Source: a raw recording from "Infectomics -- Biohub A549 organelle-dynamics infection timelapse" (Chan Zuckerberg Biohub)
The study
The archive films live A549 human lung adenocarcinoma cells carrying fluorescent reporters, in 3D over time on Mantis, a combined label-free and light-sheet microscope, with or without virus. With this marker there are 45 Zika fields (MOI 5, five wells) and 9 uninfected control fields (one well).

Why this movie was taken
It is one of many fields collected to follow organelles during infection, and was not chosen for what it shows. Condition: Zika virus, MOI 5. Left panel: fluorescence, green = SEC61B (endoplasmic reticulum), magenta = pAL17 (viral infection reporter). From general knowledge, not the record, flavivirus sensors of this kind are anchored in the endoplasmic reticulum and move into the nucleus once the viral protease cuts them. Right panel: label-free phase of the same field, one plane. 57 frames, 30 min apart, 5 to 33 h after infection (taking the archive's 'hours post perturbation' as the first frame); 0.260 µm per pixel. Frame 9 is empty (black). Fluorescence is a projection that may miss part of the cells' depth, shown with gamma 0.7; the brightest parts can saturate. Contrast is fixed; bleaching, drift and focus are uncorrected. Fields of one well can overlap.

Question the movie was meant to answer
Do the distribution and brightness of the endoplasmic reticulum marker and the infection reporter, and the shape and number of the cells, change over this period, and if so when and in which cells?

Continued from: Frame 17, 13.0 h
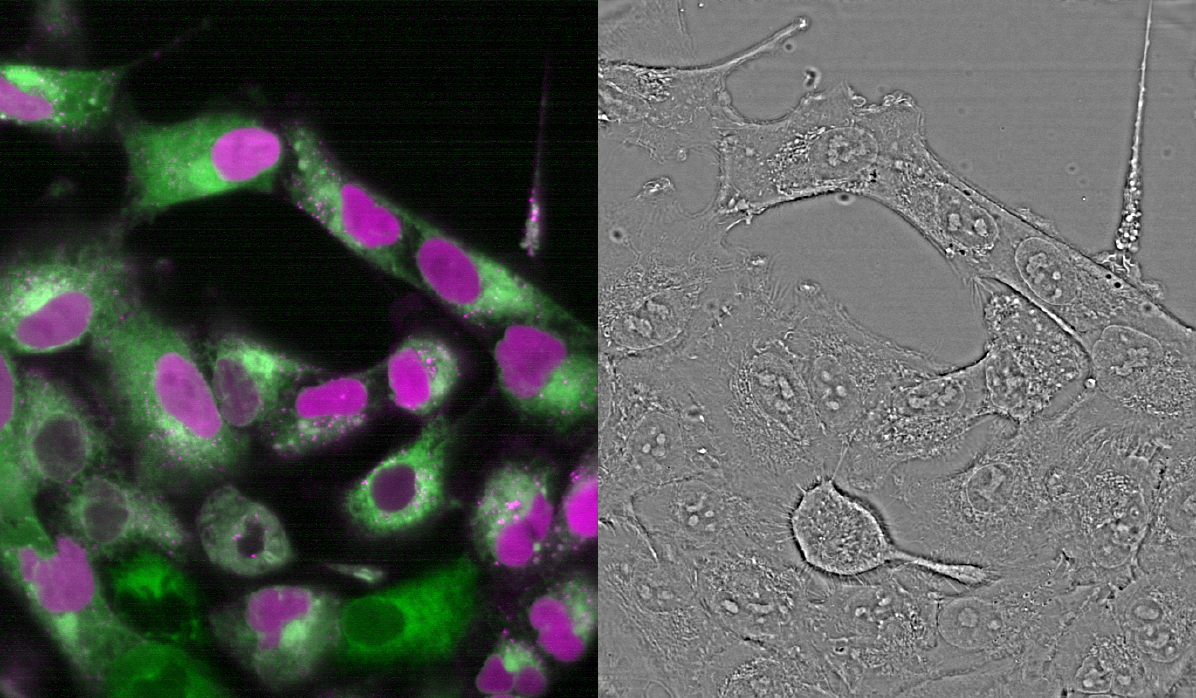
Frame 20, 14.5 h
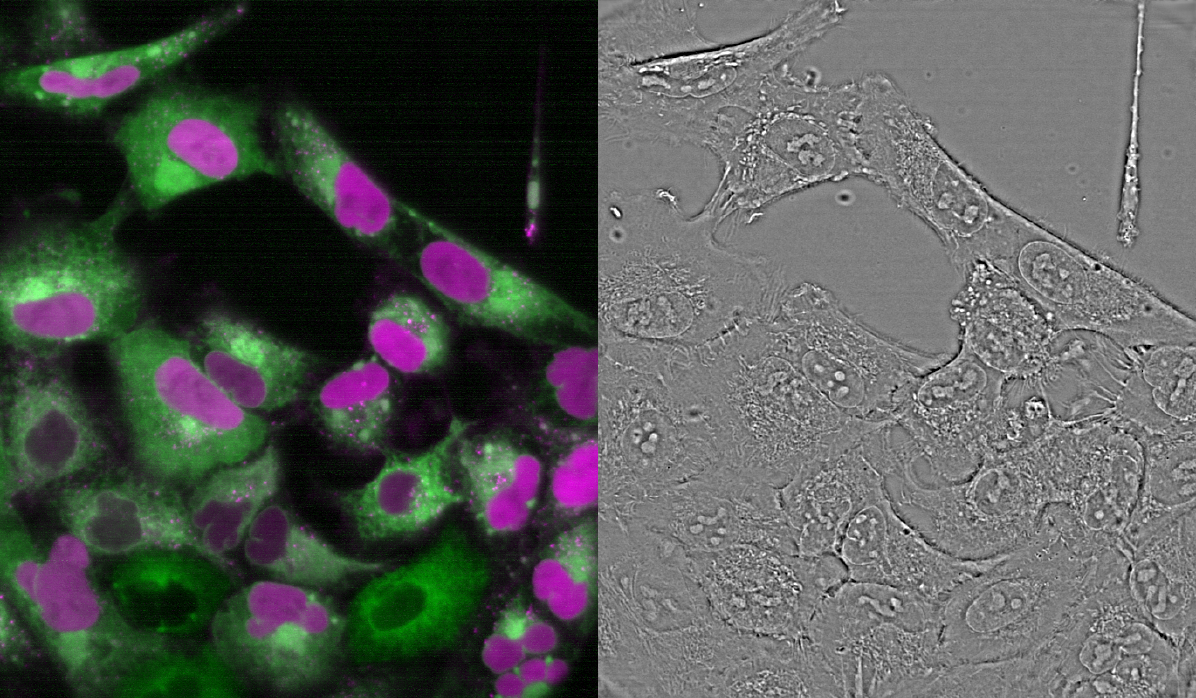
The rounded sheet cell has divided, confirming mitosis. Two daughters lay apart by 13.5 h, one drawn out along the mother's old process, and by 14.5 h both had flattened with SEC61B outlining reformed nuclei. Their nuclei hold only weak pAL17, far below the earlier daughter pair. Nuclear reassembly alone therefore does not load the nucleus with reporter, which strengthens protease cleavage in that pair, although expression differs and only about an hour has passed.

A non-dividing sheet cell, pressed against a brighter neighbour, gained nuclear pAL17 gradually and is a likely new responder, while other sheet nuclei remain dim.

Several reporter-bright nuclei are lobed around dense juxtanuclear SEC61B; one near the lower edge now has several lobes encircling it. In other work, Zika gathers ER and cytoskeleton beside the nucleus and indents it, so this may be viral remodelling, but abnormal division or early nuclear fragmentation could look similar.

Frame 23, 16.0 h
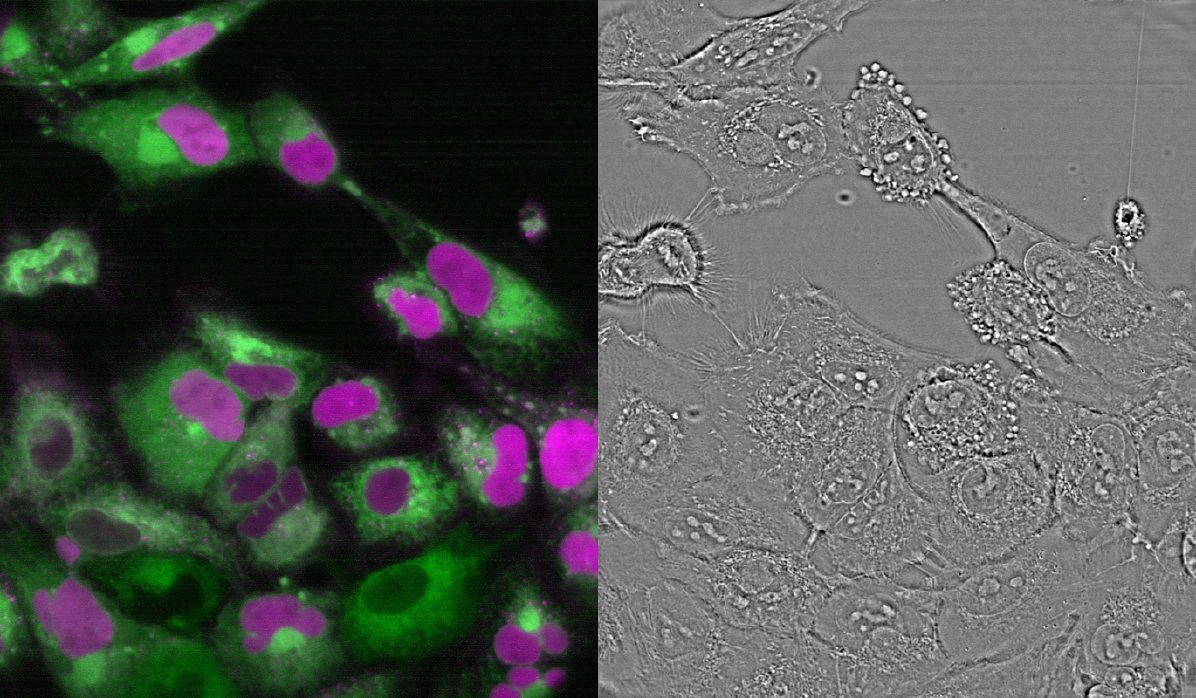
A reporter-bright cell at the left margin has entered mitosis and is probably already dividing. It still held an intact, pAL17-filled nucleus at 15.0 h, but half an hour later dark, irregular zones had replaced it as the body pulled back on strands. By 16.0 h it is compact and waisted, with two marker-excluding zones and radiating retraction fibres, as expected of anaphase or early cytokinesis. Nuclear envelope breakdown would release pAL17 while condensed chromosomes exclude it, so this loss does not mean protease activity has stopped. If its nuclear signal did report cleavage, infection has not prevented mitosis.

Three strongly reporter-positive cells, the earlier daughter pair and their former neighbour that slid up between the spindle cells, have contracted and become covered in blebs, starting with the small daughters. Their clustering suggests infection-related cortical stress. All three nuclei are intact, and the upper spindle cell, which blebbed earlier, now lies flat with a dense SEC61B ball beside its nucleus, so blebbing need not mean death.

The nuclei of the recent sheet daughters are now deeply cleft, with SEC61B lining the folds. They show at most a slight pAL17 gain, so clefting does not require strong reporter entry.

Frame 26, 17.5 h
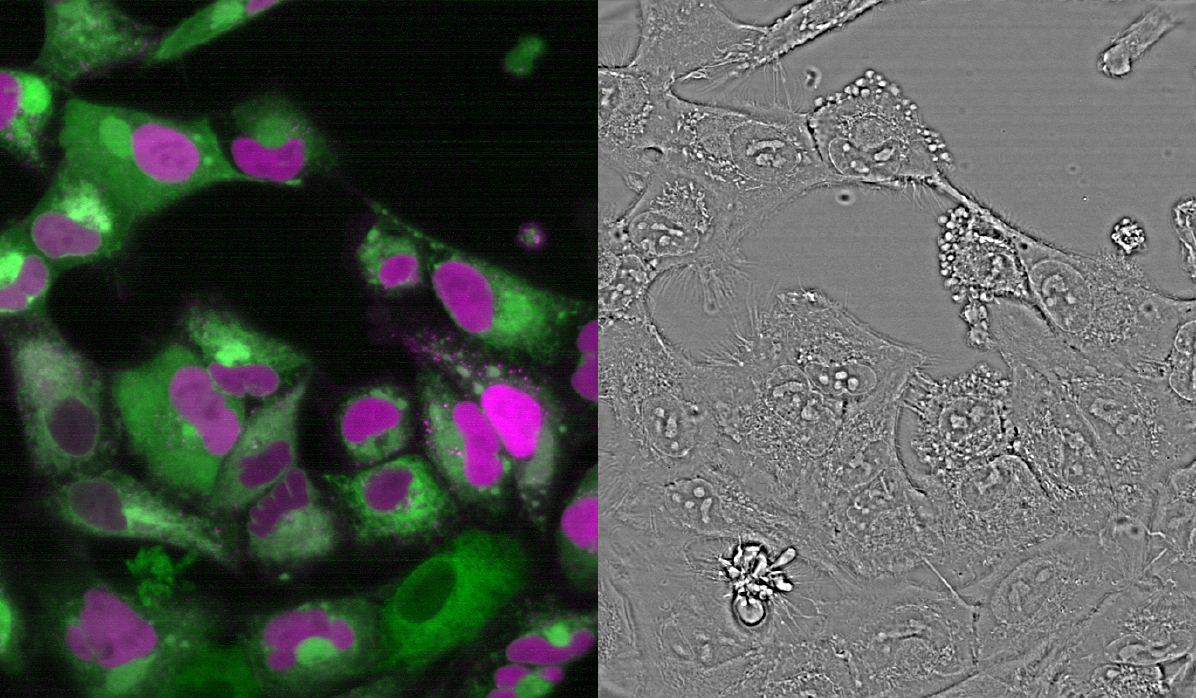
A sheet cell with no detectable reporter has died, the first convincing death here. This SEC61B-bright cell was still flat at 16.0 h, but its ER had gathered on one side of the nucleus with bright clumps around it. It contracted into a granular body with strands by 16.5 h, then broke into large, dense blebs as its dark nucleus disappeared, an apoptosis-like course. Without pAL17 anywhere in the cell, its infection cannot be read; the clumped ER leaves infection possible. Two SEC61B-bright neighbours that also lack the reporter remain spread.

The left-margin cell has divided, confirming mitosis. By 16.5 h its daughters had reformed nuclei containing pAL17, and they have since flattened along the bay. Such quick recovery fits reimport of an already released, nuclear-targeted pool, unlike the weak loading in the sheet daughters.

Blebbing persists in the three reporter-positive cells. The former neighbour's nucleus, beside the flat upper spindle cell, has bent into a crescent around SEC61B-rich cytoplasm, compatible with viral ER remodelling or contraction, while the small daughter beside the spindle has shrunk further. One dim left-sheet nucleus, next to the dying cell, has risen just above its cytoplasm in pAL17, while another remains below.

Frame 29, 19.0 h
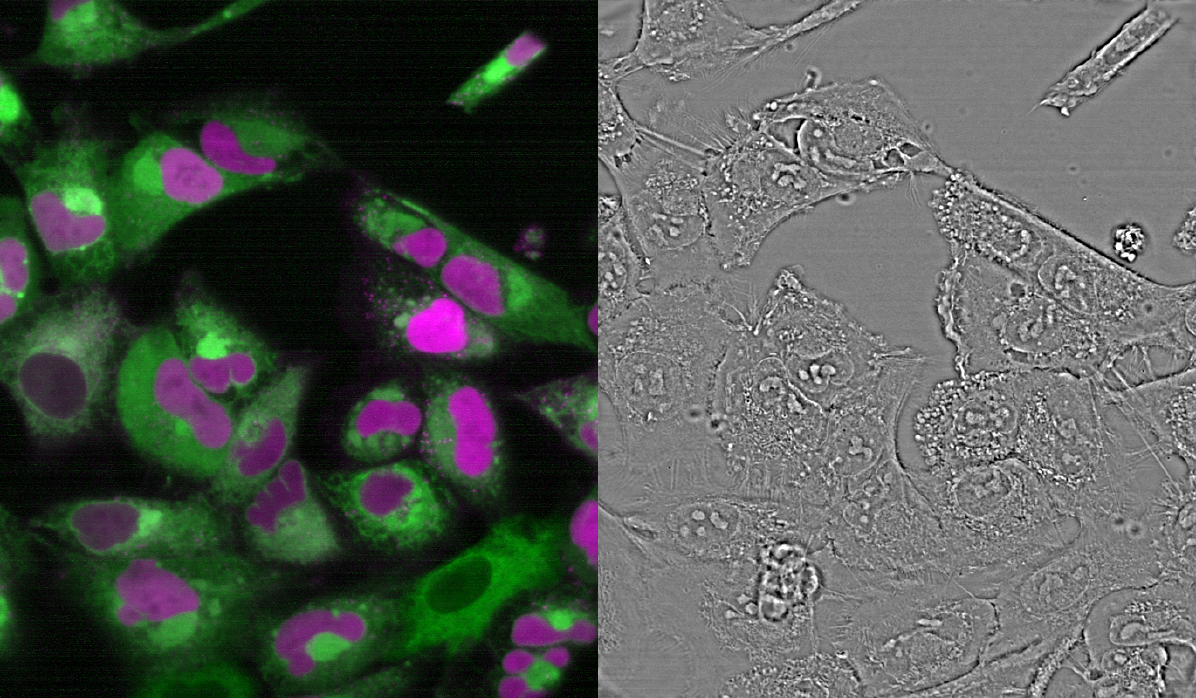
Infected-looking cells are recovering their shape at the cortex while their nuclei and ER become more distorted. The former neighbour stopped blebbing by 18.0 h and then slid against the upper spindle cell. The shrunken small daughter lost most of its blebs and flattened along the spindle, so its decline at 17.5 h was not an immediate collapse. The cell with the strongest nuclear pAL17 left its partner and spread a ruffling edge into the bay, so high reporter has not stopped migration.

The other daughter stays compact. Its oval nucleus has become kidney-shaped, and SEC61B-poor round spaces now separate clumps of ER, possibly early vacuoles or displaced organelles. In the sheet cell beside the corpse, SEC61B drew together into a compact bright bar by 18.0 h, although nuclear pAL17 only slightly exceeds its cytoplasm, so ER gathering can become obvious while reporter release is still modest. Several pAL17-bright nuclei have deepened notches around dense juxtanuclear SEC61B, which fits Zika-driven ER gathering, though contraction may contribute.

The dead cell has collapsed into a clump and lost visible SEC61B, probably through leakage or degradation. The SEC61B-bright cell that also lacks reporter survives.

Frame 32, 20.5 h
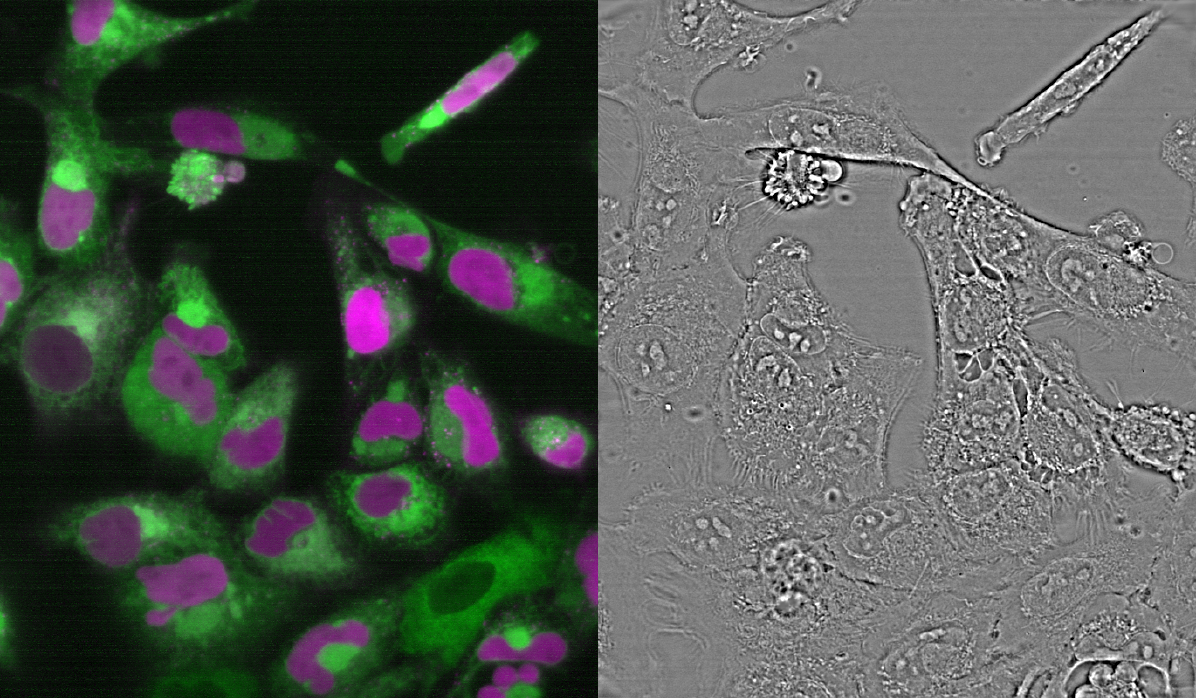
The upper spindle cell, reporter-positive and on the upper rim of the bay, has died, probably by apoptosis. At 19.5 h it was still flat, with an intact pAL17-filled nucleus and dense juxtanuclear SEC61B. Within half an hour it pulled off its neighbour and collapsed into a sphere of small SEC61B-rich blebs, with no intact nucleus. Only small pAL17-bearing fragments remained at one side, and by 20.5 h a clear bubble had swollen there, suggesting membrane failure. Mitotic rounding fits this poorly. This is the first convincing death of a cell with strong nuclear reporter, and it came about seven hours after the cell recovered from its own blebbing. The attached former neighbour, also positive and recently blebbing, survives, so the signal does not set a fixed time of death.

Reporter release is reaching the slower sheet cells. The recent sheet daughters and the cell with the ER bar now hold roughly two times as much pAL17 in the nucleus as in the cytoplasm, so their earlier dimness was a delay. At the left, a notched nucleus has become oval as its cell stretched, leaving SEC61B as a cap at one end. That indentation was therefore at least partly mechanical and reversible. The other blebbing daughter has partly spread but keeps its clumped ER.

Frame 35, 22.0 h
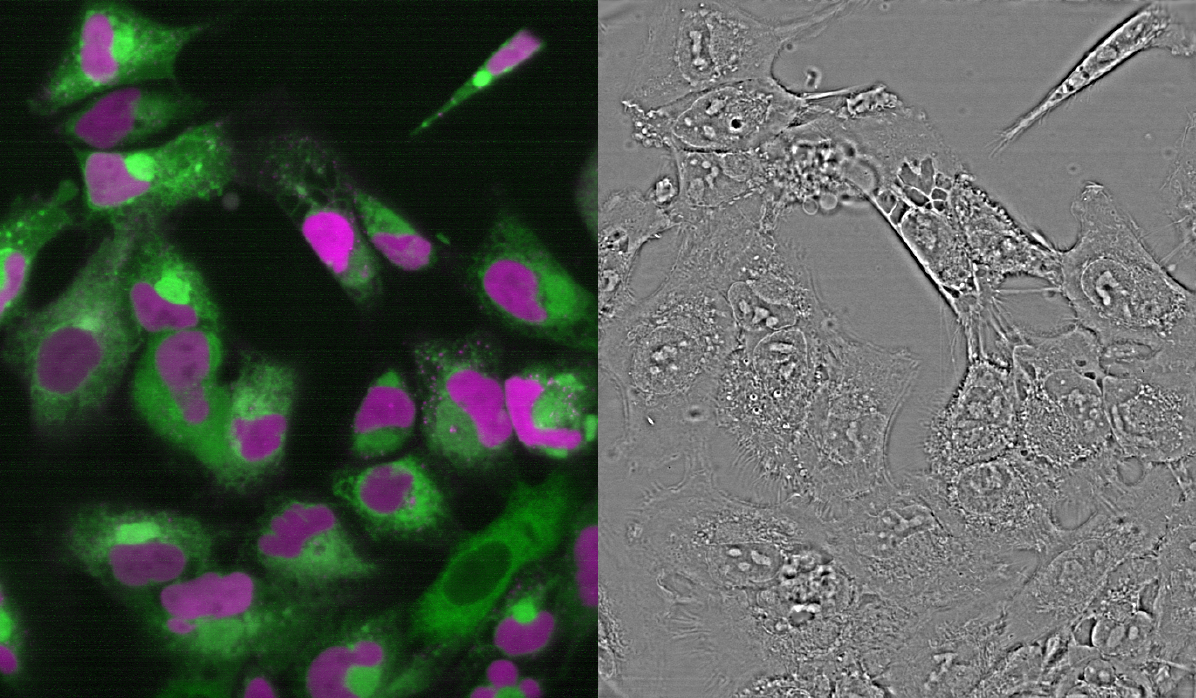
Nuclear pAL17 is now rising in the last dim sheet cells, and dense juxtanuclear ER is growing in reporter-positive cells. In the dimmest left-sheet cell, nuclear reporter went from just below its cytoplasm at 20.5 h to almost twice it. In the lower-left cell, the compact SEC61B bar, present since about 18 h, roughly doubled in dense area over 1.5 h and moved onto the nucleus's flank as its nuclear pAL17 stayed above cytoplasm. That fits Zika-driven ER gathering. The SEC61B-bright cell keeps evenly spread ER, but it carries no detectable pAL17 anywhere, so only its normal ER suggests it is uninfected.

The corpse at the bay's rim lost its SEC61B, leaving vesicles and bubbles, probably as its membranes failed. A living neighbour with compacted ER extended into its place by 22.0 h. SEC61B puncta in that extension could be engulfed debris or its own ER, so clearance by engulfment is only possible.

The cell with the strongest nuclear pAL17 pulled away from the lower group on retraction fibres and spread a thin lamella toward the rim, its sparse ER stretched into a lattice. The lower spindle cell lost its long process, leaving an SEC61B-bearing fragment. Beside it, a compact cell flattened between 20.5 and 21.0 h, revealing a bright crescent nucleus around its ER. High reporter thus remains compatible with active motility.

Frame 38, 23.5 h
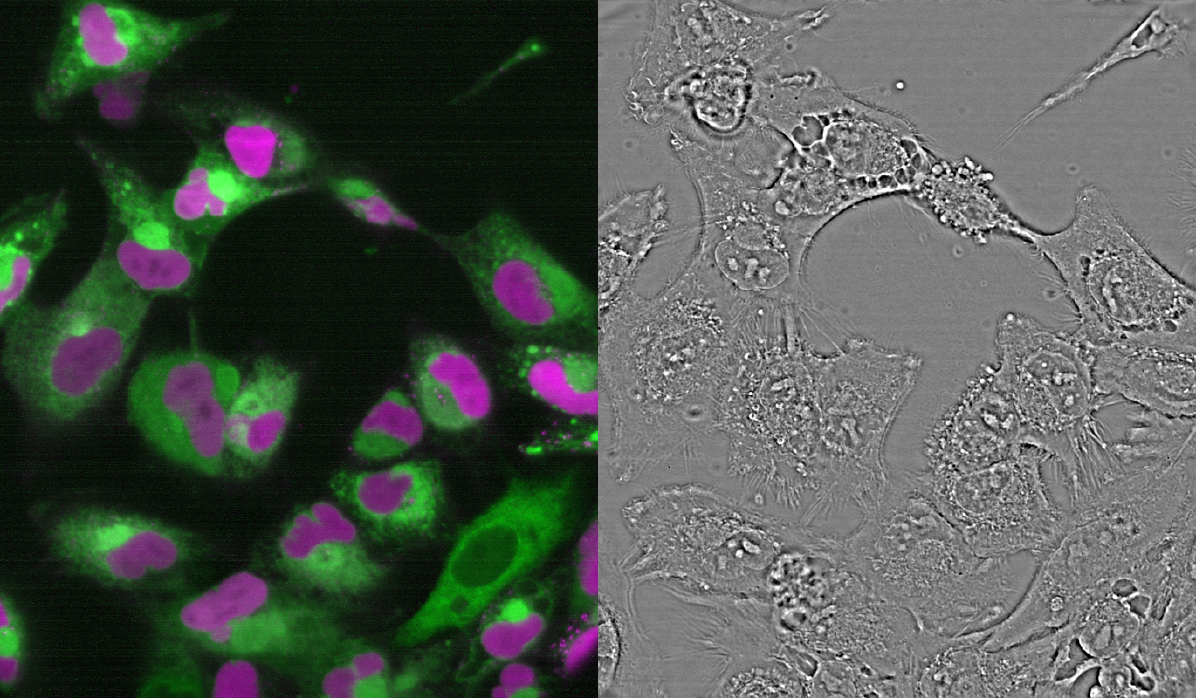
Another reporter-positive cell has died, quickly. This is the former neighbour that blebbed and recovered by 18 h, now second from the top of the rim. It was flat with an intact nucleus at 23.0 h, but half an hour later it is a compact, dense body with almost no SEC61B and only faint, lobed pAL17. Such rapid loss of both markers suggests membrane failure, though the death pathway is unclear. Its recovery bought about five and a half hours.

The cell with the strongest nuclear pAL17 detached, contracted and blebbed, then joined the rim. Clear bubbles now line its margin, but its nucleus is intact. Its small companion, one of the first daughter pair, looks worse: its nucleus shrank, appeared split by 23.0 h and is now drawn out along a tether, through stretching, early fragmentation or both.

ER reorganisation takes several forms. The rim cell's nucleus has become lobed around its compact SEC61B mass. A recent sheet daughter has curled its SEC61B into a ring with its nucleus pushed aside, resembling the ring-shaped Zika ER compartment described in other cells (PMC8699624). In the slowest left-sheet cell the ER patch has shrunk to a small bright spot as the surrounding network smooths out. The lower-left bar remains compact. The SEC61B-bright cell still lacks pAL17 throughout.

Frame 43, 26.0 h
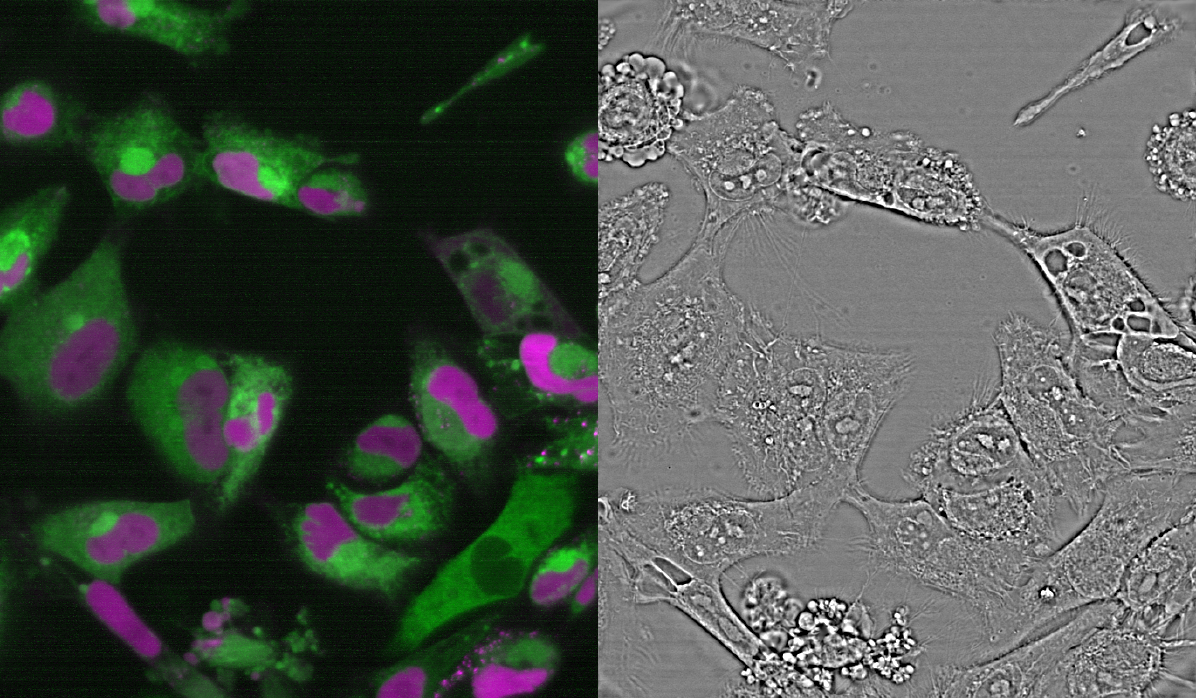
Infected-looking cells are failing in more than one way. The lower spindle cell, now on the right-hand rim, lost more than half of its nuclear pAL17 between 23.5 and 24.0 h, while faint reporter appeared across its cytoplasm and a nucleus remained. This suggests a leaking nuclear envelope, so falling nuclear signal here need not mean less protease activity. Clear vacuoles excluding SEC61B then enlarged while the cell stayed attached. In other work, Zika causes paraptosis-like death with ER-derived vacuoles (PMC9555206), but these could also be endosomal.

Near the lower edge, a reporter-positive cell with a lobed nucleus died in an apoptosis-like way: flat at 25.0 h, it was a cluster of large blebs with pAL17-bearing fragments half an hour later, then broke apart.

ER gathering was partly reversible in the lower-left cell. Its compact bar loosened between 24.0 and 25.5 h, losing about two thirds of its dense area, while its nuclear pAL17 stayed about three times its cytoplasm. In the recent sheet daughter with an ER ring, the nucleus separated into lobes by 25.0 h.

The cell with the strongest nuclear pAL17 left the rim and rounded into a blebbed sphere, its nucleus still filled. Its former companion rejoined a rim cell and its nucleus relaxed, though small pieces persist. The SEC61B-bright cell without reporter remains spread.

